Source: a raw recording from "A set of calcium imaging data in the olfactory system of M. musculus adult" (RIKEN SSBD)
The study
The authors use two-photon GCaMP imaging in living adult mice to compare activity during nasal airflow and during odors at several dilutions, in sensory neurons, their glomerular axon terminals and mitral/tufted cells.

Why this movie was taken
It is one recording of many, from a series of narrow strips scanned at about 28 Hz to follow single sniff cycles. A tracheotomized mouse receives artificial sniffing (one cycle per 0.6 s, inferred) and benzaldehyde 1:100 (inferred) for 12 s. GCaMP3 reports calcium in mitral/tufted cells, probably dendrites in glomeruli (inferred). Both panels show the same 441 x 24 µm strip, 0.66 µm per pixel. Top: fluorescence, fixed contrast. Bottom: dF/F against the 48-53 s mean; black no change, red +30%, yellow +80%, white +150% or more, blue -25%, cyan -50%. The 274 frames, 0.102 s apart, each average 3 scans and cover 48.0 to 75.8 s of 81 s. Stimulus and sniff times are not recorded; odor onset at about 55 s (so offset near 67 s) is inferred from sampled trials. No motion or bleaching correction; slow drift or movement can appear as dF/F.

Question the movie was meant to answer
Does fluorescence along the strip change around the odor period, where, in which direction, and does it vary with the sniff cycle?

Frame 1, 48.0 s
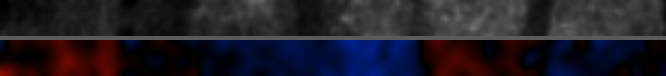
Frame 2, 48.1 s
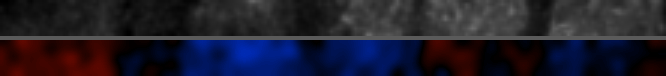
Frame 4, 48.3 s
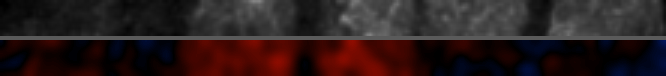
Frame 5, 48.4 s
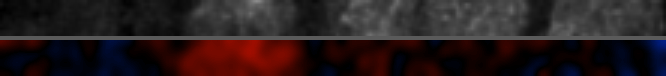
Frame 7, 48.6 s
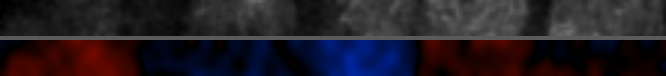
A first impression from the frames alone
Airflow rhythm and phase before odor sort glomeruli by the sign of their odor response. Seen: the two glomeruli swinging about 12% with airflow become the two suppressed ones. Per the notes, the far dim end and bright glomerulus have only 2-3% rhythm, peak about 0.2 s earlier as a pair, then are excited together within one 0.1 s step at 54.9 s and keep pulsing together (both high at 60.6 s, both low at 59.1 s). So phase, as well as amplitude, predicts the response class here. Inference: a glomerulus with high airflow drive has more activity to lose, so visible suppression may be partly a floor effect. Alternatively, receptors that respond to airflow may be antagonized by benzaldehyde, or airflow-phase groups may share circuitry. Only about six glomeruli are seen.

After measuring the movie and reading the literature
Two strongly air-pulsing glomeruli are silenced by benzaldehyde
In one strip of mouse olfactory bulb, the two of six glomeruli that pulse most with plain airflow are also the only two that end up quieter during benzaldehyde, in all four trials opened, but these are the same six glomeruli and one odor each time, so no general rule is shown.

What cannot be tested comes first. The claim that airflow rhythm and phase sort glomeruli by odor response needs many glomeruli and odors. Only one field, six glomeruli and one odor could be opened; four trials repeat the same glomeruli. With two suppressed among six, a match to the two largest rhythms has a 1 in 15 chance.

What is seen is solid for amplitude. The strip pulses at the sniff rate, 1.67 Hz. The two central glomeruli have the largest pulses in 4 of 4 trials, whatever detector pedestal is assumed, and are the only two lowered by odor in 4 of 4. Simulated sniff-locked motion gives at most 0.23%, against 9.5-24.5% measured in them. The contrast is smaller than first reported: the dF/F panel retains detector offset, and in the gray panel the dim end pulses at 8.5-12.1%, nearly tying one central glomerulus in trial 14.

Phase is weaker. The dim end and bright glomerulus share a phase in 4 of 4 trials, nearly opposite to the left central glomerulus and 0.16-0.20 s ahead of the right one. But the narrow glomerulus, also excited, lies on the suppressed pair's side in 3 of 4 raw measurements; bleed from its neighbors makes its phase undetermined. The right edge barely pulses. So phase is usable in 4 of 6 glomeruli, two against two.

The suppressed pair is not simply suppressed. The left one first rises about twofold in 4 of 4 trials, the right one 1.5-1.6-fold in 3 of 4; they then drop below their airflow minimum in 4 of 4 and 3 of 4. Trial 14 is the exception for the right one: half the rhythm, no rise, little suppression. The left one retains a small rhythm during odor, most in trial 15. Both remain low 8-9 s after odor, with a small rhythm returning.

The cause is untested. A first-sniff rise argues against antagonism alone; inhibition in the bulb or adapting sensory drive is the better guess (inference). A floor effect alone is insufficient, because the dim end dips below its own baseline range after odor in 4 of 4 trials, although slow decline may add in two. The rhythm is also not a fixed label: the bright glomerulus pulses at 1-3% before odor and 20-25% of baseline afterwards, perhaps from residual odor.

The nearest opened paper reports that visible suppression depends on baseline activity (PMC6597857). What is left is the link from airflow phase to response sign, not found in passages read. The source paper was not readable. Decisive test: airflow phase versus odor sign across many glomeruli and odors, with sensory axons imaged as well.

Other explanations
1. Receptor antagonism or inverse agonism by benzaldehyde as main cause: fits loss of rhythm and tonic signal; does not predict the rise in C (4 of 4) and D (3 of 4), but trial-14 D has no rise and fits it. Untested. 0.17.
2. Floor effect as a sufficient account: against, A dips below its baseline 5th percentile after odor in 4 of 4, so a weakly rhythmic glomerulus had activity to lose; drift may add in two trials. For: trial-14 D lost no more than its airflow swing. A floor in B, E, F is untested. 0.12.
3. Phase groups sharing circuitry or receptor class: A and E (2 of 2 excited glomeruli with usable phase) versus C and D; B and F do not support it. 0.08.
4. Chance: the two suppressed of six being the two largest rhythms has probability 1/15 = 0.067; not excluded.
5. Motion, focus, bleaching: as source of the main pattern below 0.03.

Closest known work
Nearest, PMC6597857 (passages opened): artificial inhalation, M/T calcium imaging; detecting suppression depended on baseline activity. Same: baseline dependence of visible suppression. Differs: cells, odor inhalation at 0.25 Hz, no sorting of response sign by airflow phase in the passages read.
PMC8059884 (passages opened): M/T suppression nearly always accompanied by reduced glutamate; biphasic glutamate responses in 26 of 748 responding pairs. Differs: no airflow predictor in passages read.
PMC13116878 (passages opened): glomerulus-specific basal activity partly driven by airflow, said to permit graded decreases to odor. Differs: no sniff phase.
PMC7378796 (passages opened): baseline sniff coupling separates mitral from tufted cells, whose odor responses differ. Same logic, by cell type and not glomerulus.
PMC11908152 (passages opened): odor-suppressed M/T glomeruli, benzaldehyde among odors; no airflow predictor in passages read.
PMC7335155 (passages opened): mixture antagonism in sensory neurons; background for rival 1.
Left as new: only the pairing of airflow phase with response sign, on four glomeruli, untested beyond this field.

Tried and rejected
Tests needed but not possible: many glomeruli and odors; raising tonic activity in weak glomeruli; sensory-axon imaging. Gap subtraction to rescue B's phase: depends on the gap chosen; at one frequency, bleed from A and C cannot be separated from B's own signal. Column-wise amplitude v odor change: rho -0.51 to -0.75, columns not independent; glomerulus-level rho -0.60 to -0.89 with n=6, same glomeruli each trial. Registration of D during odor fails when the region goes dark (shift up to 6.7 um), so slow motion during odor is not measured there. Earlier statement that A, B and E start together was true of trial 12 only. Statement that C loses its rhythm entirely was too strong. Both withdrawn.

Projection, averaging, excerpting: the 3-scan mean gives 0.1 s frames, about 6 per sniff, enough for the rhythm but poor for onset order. Motion-only simulation gives rhythm of at most 0.23% per region against measured 9.5-24.5% in C/D and 1.3-3.2% in E; B in trial 15 and F are closer to it. The 4 um blur and out-of-focus light mix B with its neighbors. dF/F clips at 150%, and 1.4-3.5% of E's gray pixels saturate during odor, so E is underestimated. The excerpt stops at 75.8 s: recovery not seen. No duplicated frames. The 24 um strip cannot show axial motion.

